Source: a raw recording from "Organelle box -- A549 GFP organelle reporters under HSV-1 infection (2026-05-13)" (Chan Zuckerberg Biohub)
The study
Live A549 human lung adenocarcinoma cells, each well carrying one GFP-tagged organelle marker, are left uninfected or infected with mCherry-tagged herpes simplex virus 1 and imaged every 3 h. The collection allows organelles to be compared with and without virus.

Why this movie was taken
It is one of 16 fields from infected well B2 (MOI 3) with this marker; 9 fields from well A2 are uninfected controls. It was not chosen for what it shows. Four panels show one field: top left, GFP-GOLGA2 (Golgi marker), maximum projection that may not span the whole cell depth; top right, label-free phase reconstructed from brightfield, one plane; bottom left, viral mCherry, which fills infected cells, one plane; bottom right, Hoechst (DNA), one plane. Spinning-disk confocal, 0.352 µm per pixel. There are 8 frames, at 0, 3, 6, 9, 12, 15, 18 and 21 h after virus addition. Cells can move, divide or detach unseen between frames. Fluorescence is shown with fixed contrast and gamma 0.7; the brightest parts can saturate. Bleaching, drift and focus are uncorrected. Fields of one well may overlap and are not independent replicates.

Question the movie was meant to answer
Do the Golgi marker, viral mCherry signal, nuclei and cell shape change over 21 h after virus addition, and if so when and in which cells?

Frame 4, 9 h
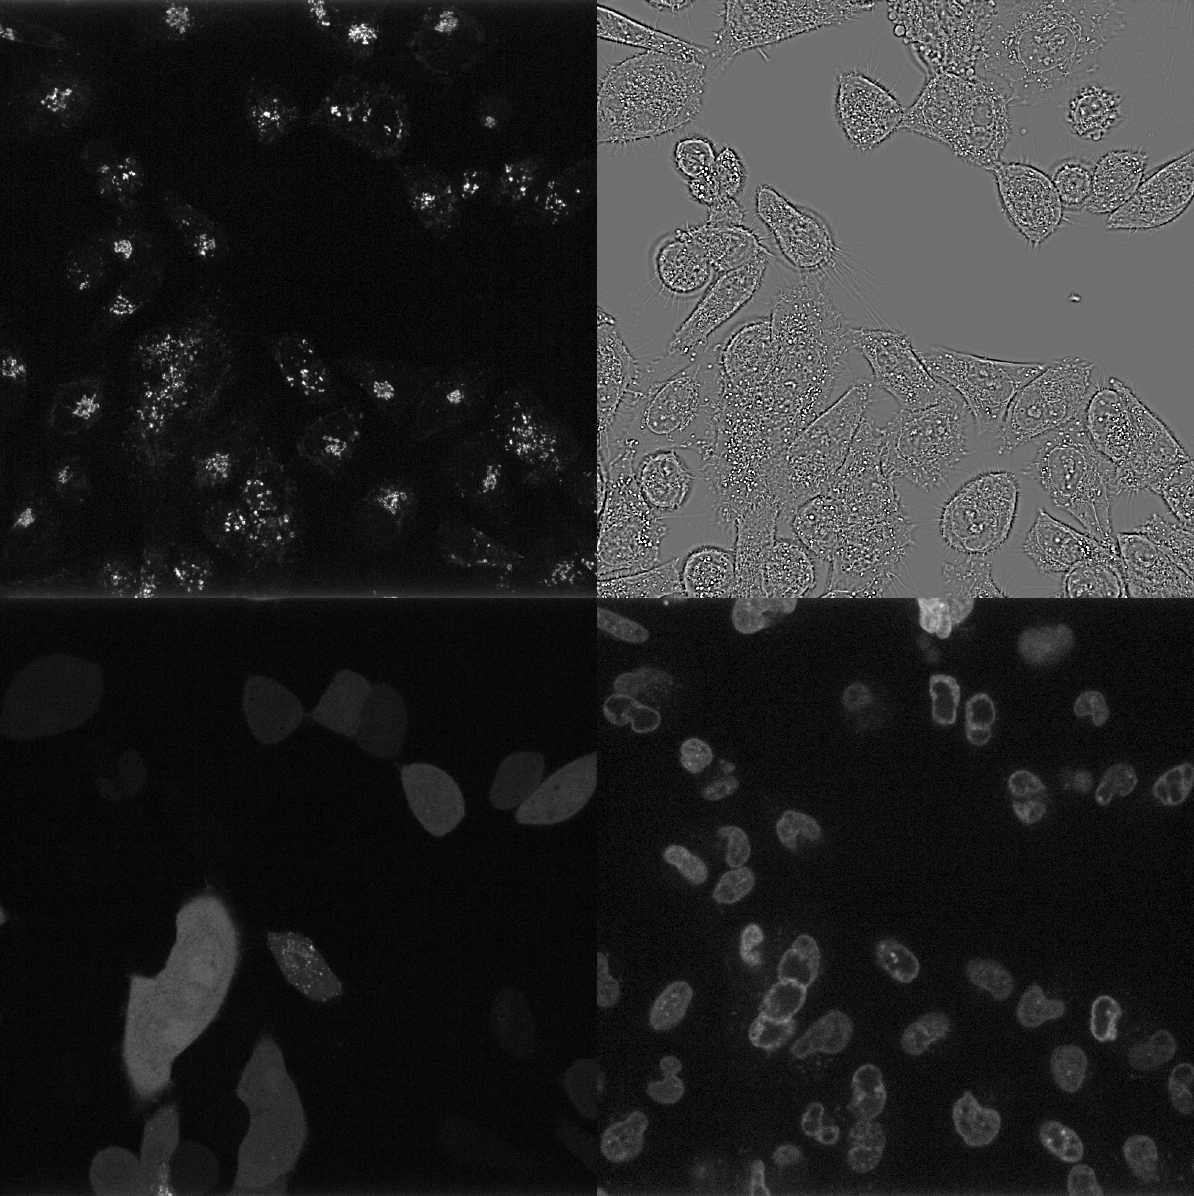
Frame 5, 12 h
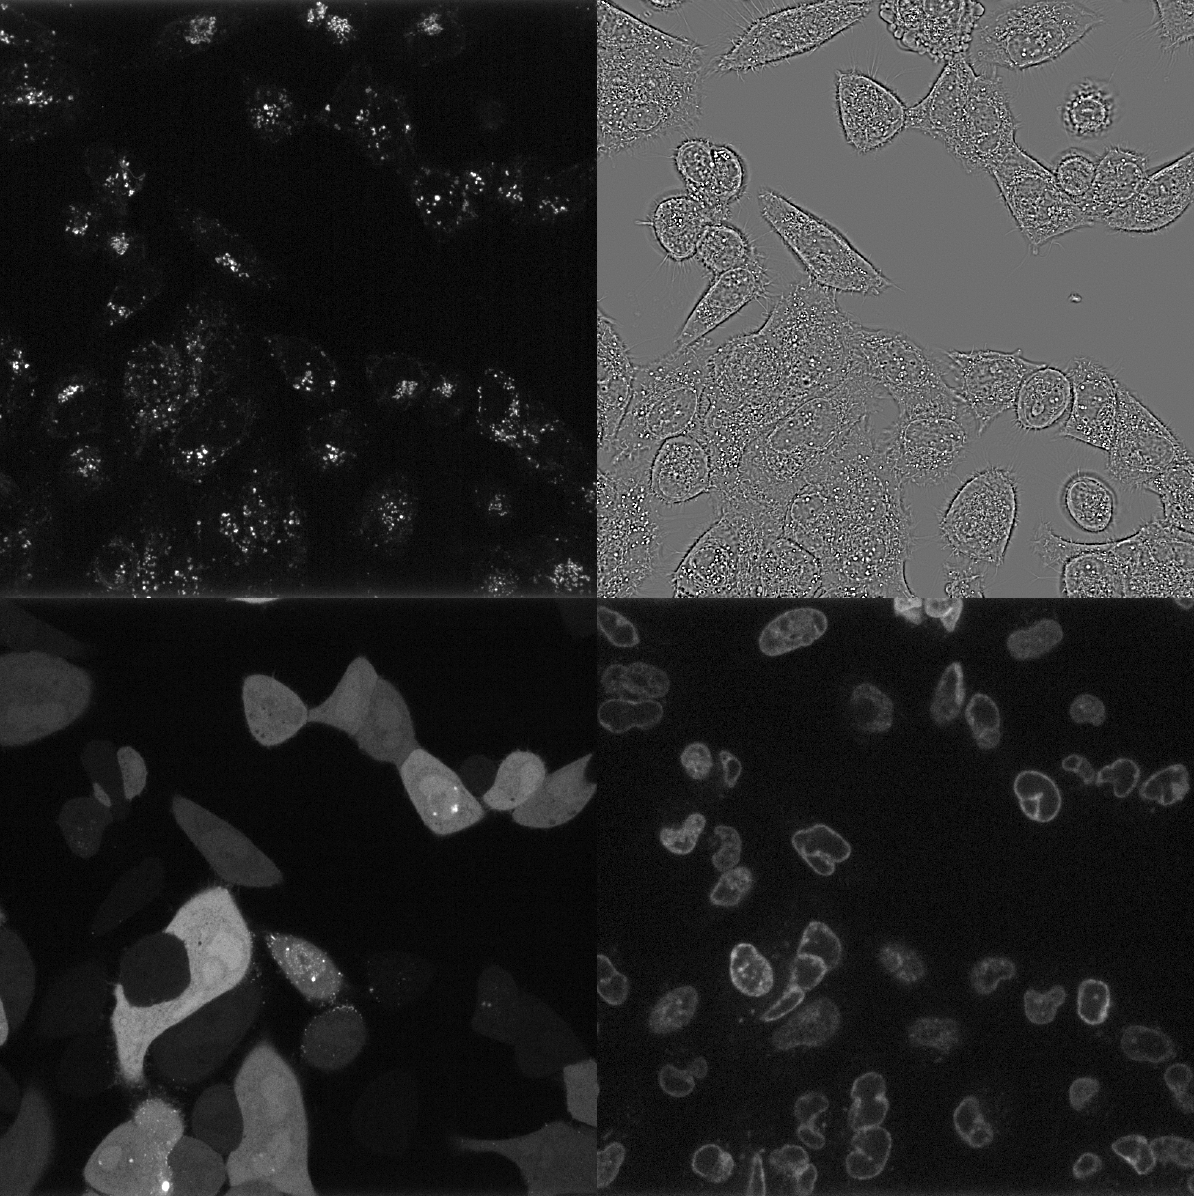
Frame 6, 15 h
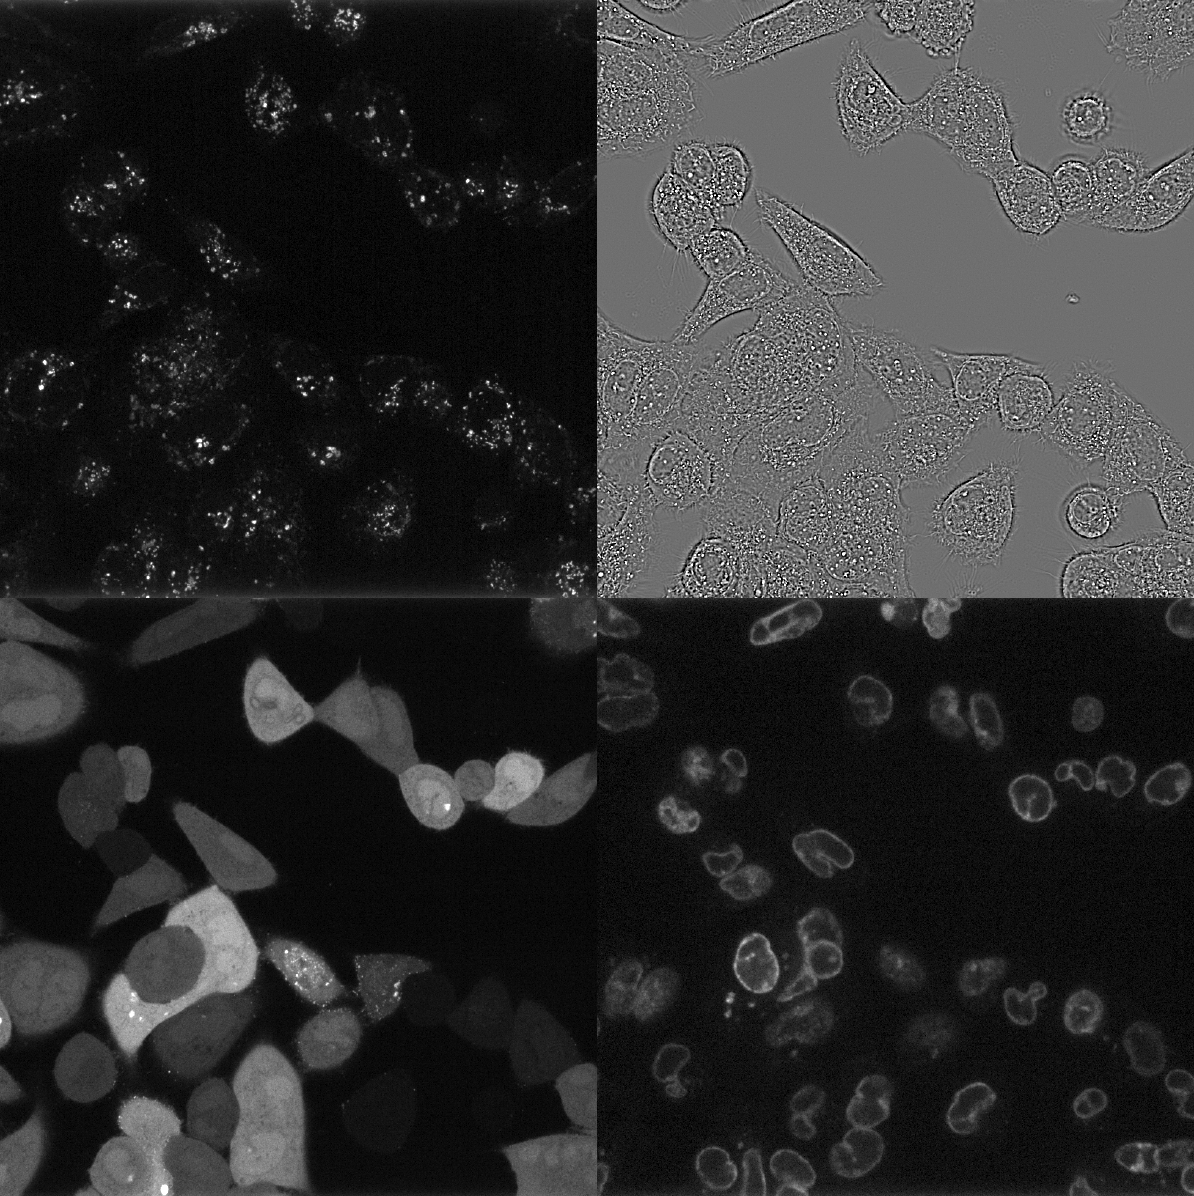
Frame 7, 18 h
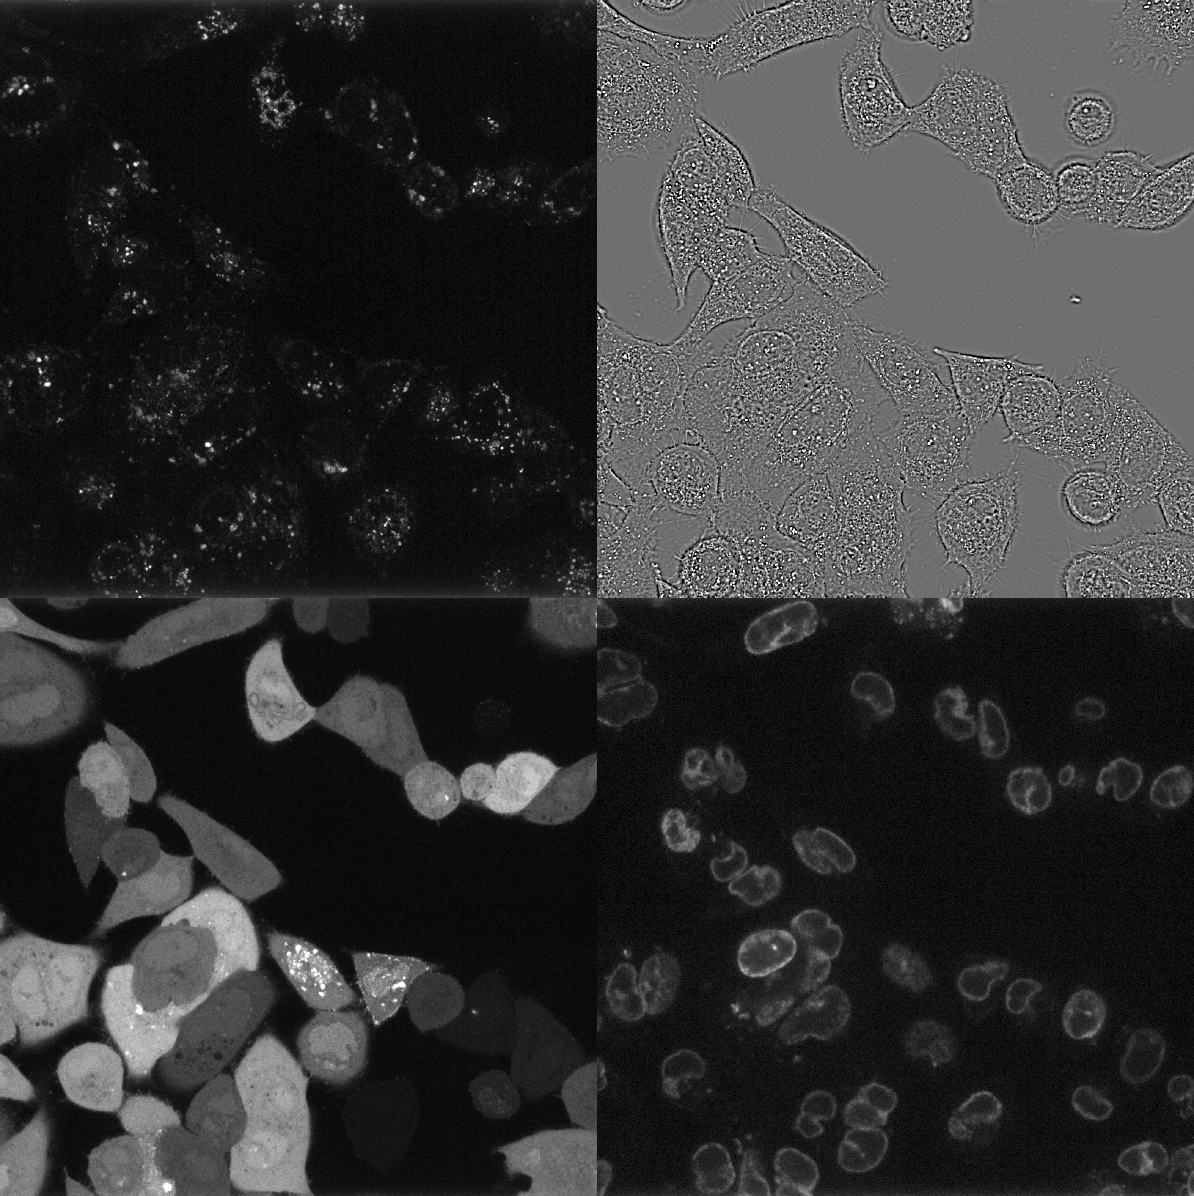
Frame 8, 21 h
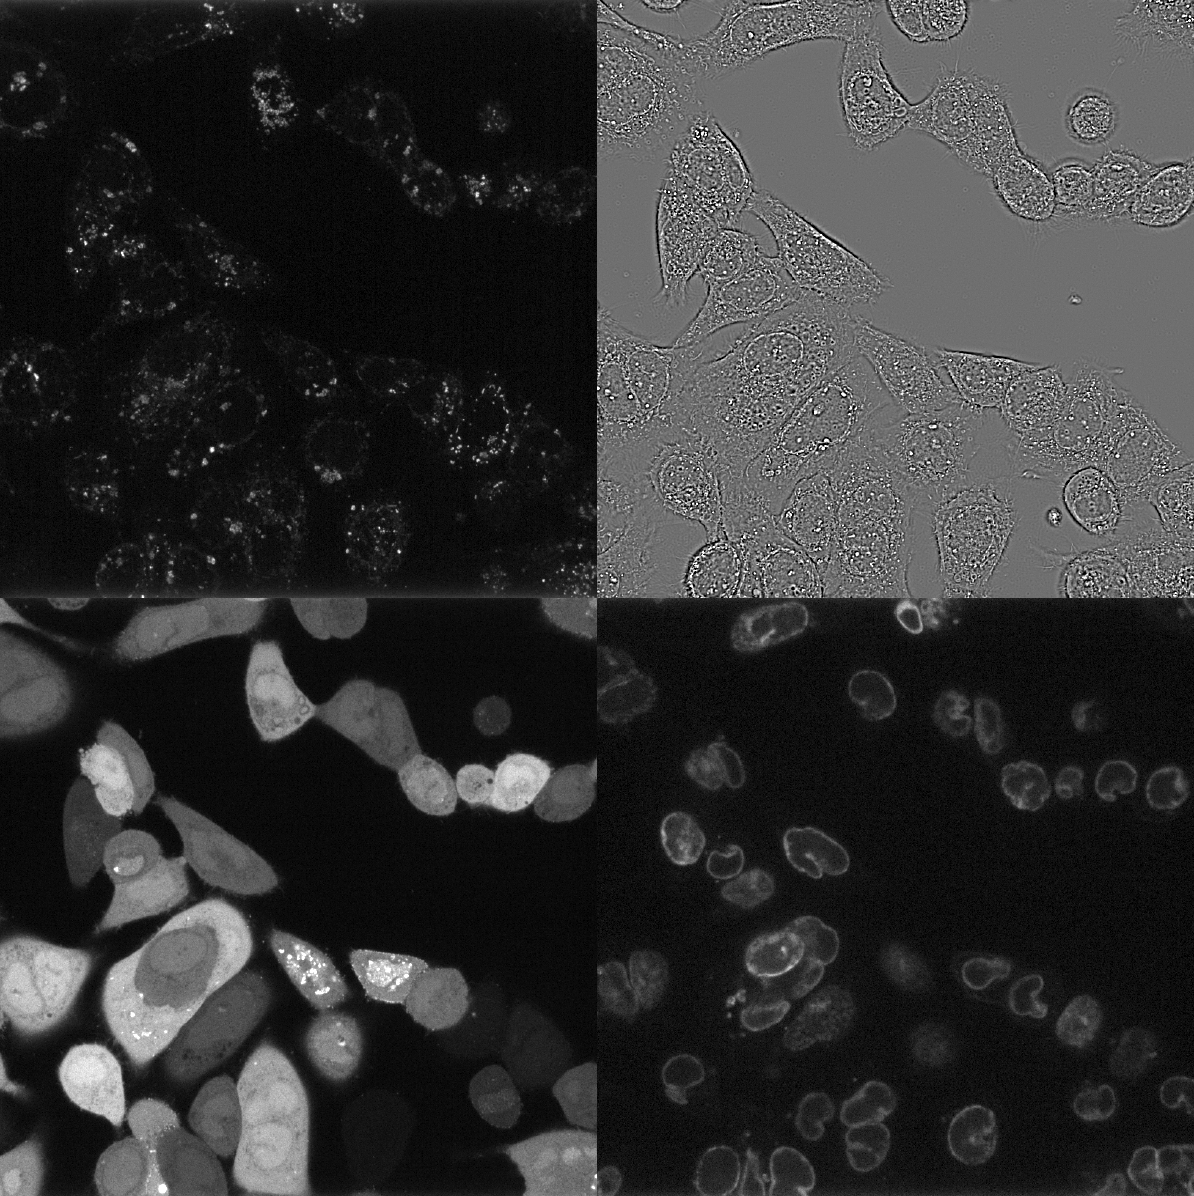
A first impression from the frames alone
A syncytium closes around a neighbour that does not fuse yet expresses its own reporter. Seen: at 9 h the bright area has a concave notch on one flank. At 12 h a round, almost reporter-free cell sits there, and by 15-21 h bright cytoplasm appears to surround it. Its mCherry rises steadily but stays below the host's, and the border stays sharp for at least 9 h. Established: HSV-1 glycoproteins can drive fusion, and free cytoplasmic reporter would mix quickly after fusion. Inference: an entosis-like cell-in-cell, or a fusion-resistant cell that the syncytium flows around. The slow rise fits its own infection better than leakage. Enclosure in depth is unproven in one plane.

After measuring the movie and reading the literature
Herpes-infected fused cell partly wraps an unfused neighbour
In a herpes-infected culture, a cell with several nuclei spreads part-way around a rounded neighbour that keeps a sharp border for nine hours and lights up later with the virus reporter; similar pairs occur in other fields, but no depth data show that one cell is inside the other.

Whether one cell lies inside the other could not be tested: that needs depth, and mCherry and Hoechst are single planes. In the plane available the answer is no: at 21 h one side of the inner cell still meets background directly.

What is seen is a growing partial wrap. Three nuclei apart at 3 h lie in a row inside one evenly mCherry-positive area at 6 h, as expected if herpes simplex virus 1 had fused those cells; the fusion itself was not seen. A rounded neighbour, visible in phase by 6 h, sits in a notch at 9 h. From 12 to 21 h the share of directions in which it meets brighter cytoplasm first rises from 0.60 to 0.82 (0.61 to 0.86 by the first version). Neither of two ordinary touching pairs shows such growth. The border stays mostly below 2 µm wide, so free mixing of the reporter did not occur.

The inner cell's mCherry climbs from about 8-11% to 41-46% of the host's in cytoplasm and then levels off. Its own infection is the better reading: its nucleus has a peripheral chromatin rim by 12 h, its nucleus later exceeds its cytoplasm, and an unwrapped dim neighbour brightens over the same hours. Its ratio is higher than that neighbour's, however (0.41 against 0.28), so limited leakage is not excluded without photobleaching.

Lodged or wrapped cells occur in 3 of 3 other infected fields opened, all from one well. The full sequence, with a multinucleated host and a clearly later inner cell, holds in 3 of 5 pairs including this one. B_2_10 contradicts the order, since the right-hand cell was brighter at 9 h; B_2_14 right is unclear. Growth is also uneven: the B_2_14 centre score falls at 21 h as contrast fades, and B_2_11 is unreadable at 18 h. Uninfected fields lack the label, so a link to infection is untested.

Why this neighbour does not fuse is unknown. Loss of surface nectin1 after infection, shown in keratinocytes, is one candidate. The nearest known process, entosis in adherent epithelium (PMC5505699), involves full engulfment without virus; here the wrap is partial and the inner cell does not shrink. A neighbour pressed into, or leaning over, a spreading syncytium explains the pictures equally simply. Searches found no description of this arrangement with HSV-1, within open-access titles and abstracts. The finding is a real geometry of modest novelty.

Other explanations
1. Inner cell partly above or below the host, plane slicing both (about 0.3 as part or all of the geometry; overlaps with the cup reading, so the figures do not sum to 1). For: round phase outline at 18-21 h, single planes. Against: bright cytoplasm lies beside it in the same plane. Needs depth; cannot be run on these files.
2. Full entosis-like cell-in-cell (about 0.1). For: growing wrap, flattened adjacent host nuclei. Against: open side, no shrinkage (570, 603, 679 µm2 at 12, 15, 21 h), no vacuole seen. Needs membrane/LAMP1 stain; cannot be run.
3. Leakage through a small pore (about 0.1). For: rising ratio, higher than in the unwrapped neighbour. Against: plateau below 1, sharp border, unwrapped cell also brightens. A flat interior does not discriminate. Needs photobleaching; cannot be run.
4. Haze from the bright cell explaining the late signal (under 0.05); it may contribute at 12 h, when values rise within 5 px of the border.
5. Display, saturation or drift (under 0.02).

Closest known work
Nearest opened: PMC5505699 (passages), mitosis-driven entosis in adherent epithelial cells. Same: a rounded live cell taken into an adherent neighbour. Differs: no virus, ROCK-dependent, full engulfment shown by 3D imaging. Left as new: at most, partial wrapping of an unfused neighbour by an HSV-1-positive multinucleated cell.
PMC10950026 (passages): HSV-1 gD lowers nectin1; a possible reason for non-fusion; no wrapping in the passages read.
PMC10907354 (opened; virus, viral, A549: no match): entosis review; its abstract describes crescent-shaped outer nuclei.
PMC13556964 (opened; cell-in-cell, entosis, engulf, A549, superinfection: no match): syncytium-forming HSV-1 review.
PMC9241892 (not opened; abstract): alphaherpesvirus superinfection exclusion.
Searches covered open-access titles and abstracts only.

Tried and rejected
Could the data handling produce it? Single mCherry and Hoechst planes could make a tilted overlap look like wrapping: not excluded. mCherry is not a projection or average here; the GFP projection was not used for enclosure. Pairs outside the main movie were picked by eye.

Measurements against or unusable: B_2_14 centre wrapped share 0.53, 0.77, 0.80, then 0.50 at 21 h, when contrast is low. B_2_11: 0.58, 0.72, 0.77 at 9-15 h, unreadable at 18 h, 0.68 at 21 h; its inner body holds two nuclei, so "unfused" there means only not fused with the host. B_2_10: 0.38, 0.50, 0.90, 0.85, with 41% and 31% of rays off frame at 12 and 15 h, and the inner cell initially brighter. B_2_14 right: 0.93, 1.0, 1.0 (all). Several host points in a check were misplaced (B_2_14 both pairs), so that call is used only for the main pair.

Segmentation merged with the lower neighbour at 18 h (1427 µm2) and at 21 h in a check (8667 px); both discarded. Channel-registration correlation failed at the search limit, so small nuclear overlap is undecided. Two near-black control points in a check scored 0.72-0.74 from noise. Inner cytoplasm has more Hoechst signal than host cytoplasm (67-179 against 37-62); unexplained, and it could be an out-of-focus nucleus, which would fit stacking.

